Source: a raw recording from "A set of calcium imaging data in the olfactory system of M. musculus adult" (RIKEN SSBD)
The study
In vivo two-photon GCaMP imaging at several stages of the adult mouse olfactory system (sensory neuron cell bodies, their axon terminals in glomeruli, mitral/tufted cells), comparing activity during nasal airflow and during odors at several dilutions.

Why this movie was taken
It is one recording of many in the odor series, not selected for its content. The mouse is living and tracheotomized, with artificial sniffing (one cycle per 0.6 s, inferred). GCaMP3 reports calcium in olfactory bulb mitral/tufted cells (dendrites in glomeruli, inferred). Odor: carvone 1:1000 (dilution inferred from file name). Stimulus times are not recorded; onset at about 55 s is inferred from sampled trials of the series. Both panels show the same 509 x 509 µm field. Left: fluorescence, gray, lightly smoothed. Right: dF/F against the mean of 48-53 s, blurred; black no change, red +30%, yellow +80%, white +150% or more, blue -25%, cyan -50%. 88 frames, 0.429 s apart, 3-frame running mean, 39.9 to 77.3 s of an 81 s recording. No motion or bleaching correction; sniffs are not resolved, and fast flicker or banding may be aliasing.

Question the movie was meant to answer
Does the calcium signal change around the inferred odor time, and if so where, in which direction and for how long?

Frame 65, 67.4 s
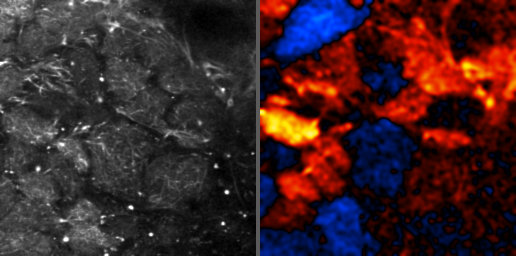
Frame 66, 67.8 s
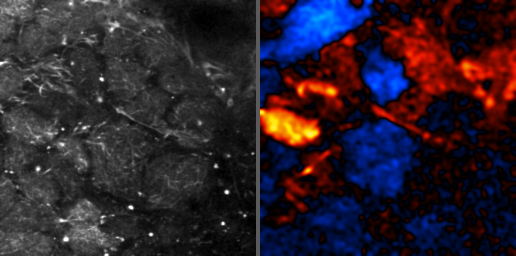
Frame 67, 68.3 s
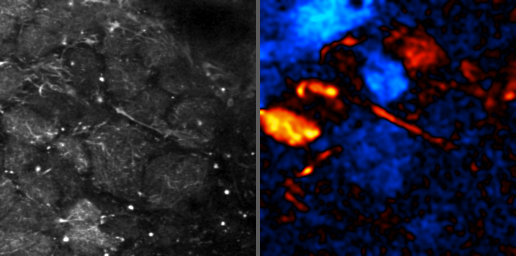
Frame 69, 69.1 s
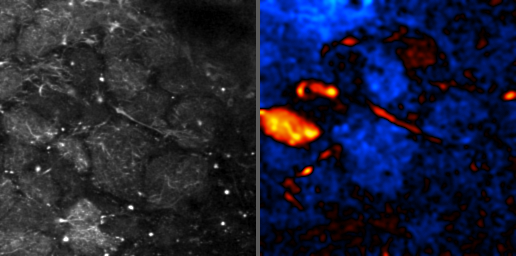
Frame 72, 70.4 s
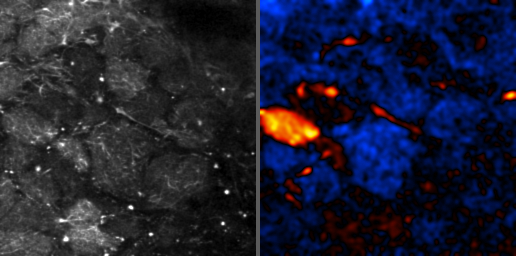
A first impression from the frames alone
One glomerulus keeps firing-like calcium about 10 s after its equally strong neighbours stop. Frames: most strong responders reach baseline within about 1 s of the drop, while this one falls only from about +77% to +50% and is still near +35% at the end, filling its borders. Its rundown during odor was also slower. Established: GCaMP3 decays far faster than this, so calcium entry must continue. Inference: odorant retained on high-affinity receptors, slow sensory transduction shut-off, or self-sustaining depolarization among sister cells through dendritic glutamate and gap junctions. Slow rundown together with slow offset would fit a saturated receptor. The notes report it in two repeats with full recovery between trials.

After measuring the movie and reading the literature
One glomerulus stays active after odor ends
When carvone stops, almost every strongly responding patch in this field of a mouse's olfactory bulb loses its calcium signal within a second or two, but one whole glomerulus still keeps about half of its signal nine seconds later, in all three trials examined.

First, what could not be done: no axon-terminal recording, dilution series, second odor, drug, stimulus trace or source paper was available. The cause is untested. One further test, whether slow rundown during the odor goes with slow offset, was run and came out against the first reader.

The observation itself holds. Carvone excites many dendritic patches of mitral/tufted cells at about 55.5-56 s; about 12 s later they fall together. One glomerulus at the left edge drops by about a third in step, then declines slowly: +124% at the end of the odor, +81% at 68.7 s, +58% at 77 s. An equally strong neighbor is at -4% by 68.7 s. When I split all strong responders automatically into 27 segments, the 3 pieces of this glomerulus keep over 20% of their signal at 76 s, and 0 of the 24 others do, in each of 3 trials. Its absolute signal, which no detector offset can distort, is 45-49% retained at 76.5 s.

It is not the only thing that lasts. Two thin-dendrite segments stay above 30% at 69.5 s and are gone by 76 s. A small spot cut by the right edge stays at or above its end-of-odor level to the end. The strip next to the glomerulus keeps about a tenth.

It is not produced by the processing. The frames are a single plane; a 1.3-s running mean cannot make a 9-s tail; shifts are 0.3 px or less; the surround falls below baseline. The excerpt ends at 77.3 s, so 9 s is a lower limit. Baselines of the three trials are level, so it recovers between them, over an unknown interval.

Neighbors with the same indicator stop within a second or two, so continued calcium entry is a fair inference. Where it comes from is open. Prolonged sensory drive is my leading guess at about 50%; self-sustained activity among sister cells and trace odor at a sensitive receptor follow. The argument from slow rundown fails: 5 of 8, 1 of 4 and 4 of 7 slowly declining segments do not persist, and those that do are all pieces of this glomerulus.

The nearest paper I opened, PMC8059884, already shows glutamate input that returns slowly after odor offset in particular glomeruli. What is left is a longer, calcium-level case with matched neighbors that stop. Two papers I could not open, Patterson 2013 and Matsumoto 2009, report by title an odor afterimage and persistent mitral discharge, and may leave less. PMC13066794 finds mostly inverted post-odor states, as in most segments here. I call this a clean new case of a known kind, from one field of one mouse.

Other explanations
(1) Self-sustained depolarization among sister M/T cells (dendritic glutamate, gap junctions, external tufted cells): about 25%. For: whole-glomerulus extent, partial drop then slow decline; mitral responses outlasting sensory input are reported at single-inhalation scale (PMC6597857). Against: smooth decline with no abrupt end within the excerpt. Untested. (2) Trace odor lingering in tubing or nose, read only by the most sensitive receptor: about 20%; it overlaps with the leading explanation. For: same in all trials, slow decline. Against: 24 other strong segments show no lasting tail and most undershoot. (3) Slow calcium clearance or buffering in these dendrites: about 4%. Against: fast partial drop, then a slow tail, in the same pixels. (4) Drift, edge or display artefact: under 1%. Measured shifts 0.3 px or less; all three horizontal thirds persist; surround falls below baseline. (5) Tonic versus sniff-locked residual: undecided. Power at the possible sniff alias falls from 22, 20, 19 to 1.1, 1.5, 5.9, but the running mean suppresses that band and the signal itself is smaller.

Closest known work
Nearest opened: PMC8059884. Glutamate onto M/T dendrites shows prolonged increases returning slowly to baseline after odorant offset, differing between glomeruli for one odor and between odors for one glomerulus. Same: slow, repeatable, glomerulus-specific offset. What is left as new: a postsynaptic calcium case lasting at least 9 s, with amplitude-matched neighbors that stop, in 3 of 3 trials. PMC13066794 (opened): post-odor M/T glomerular activity informative for tens of seconds but mostly inverted; the undershoot in most segments here fits, while this glomerulus keeps its sign. PMC4219419 (opened): 15-s odors; some mitral cells with slow rise and slow decay, tufted cells adapting fast. PMC6597857 (opened): mitral responses outlasting sensory input after single inhalations. PMC5719977 (opened): adaptation to long odors, nothing matching in the passages. PMC5960692 (opened): fly post-odor activity, cites Patterson 2013 for the vertebrate bulb. Not opened: Patterson 2013 PMC3761593, odor afterimage (not open); Matsumoto 2009, odor-induced persistent discharge of mitral cells (reference seen). Either could already cover this; judged by title only.

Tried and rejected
Drift rejected (registration in checks failed and was rerun). Duplicate files rejected: mean pixel difference 0.016-0.021 and offsets up to 0.45 px. Amplitude as cause rejected by matched pixels and TOPR. Surround contamination rejected: ring falls below baseline. Build-up over trials rejected. Detector offset rejected: absolute-dF retention gives the same answer. Projection, averaging, excerpting: single-plane frames; the 3-frame running mean spans about 1.3 s and can smear an offset by about one frame each way, not 9 s; the excerpt ends at 77.3 s, so it sets only a lower limit and hides the recovery. Strict uniqueness rejected (right-edge spot). Slow rundown as a predictor rejected. PMC9352350 gave no match for carvone or prolonged responses.

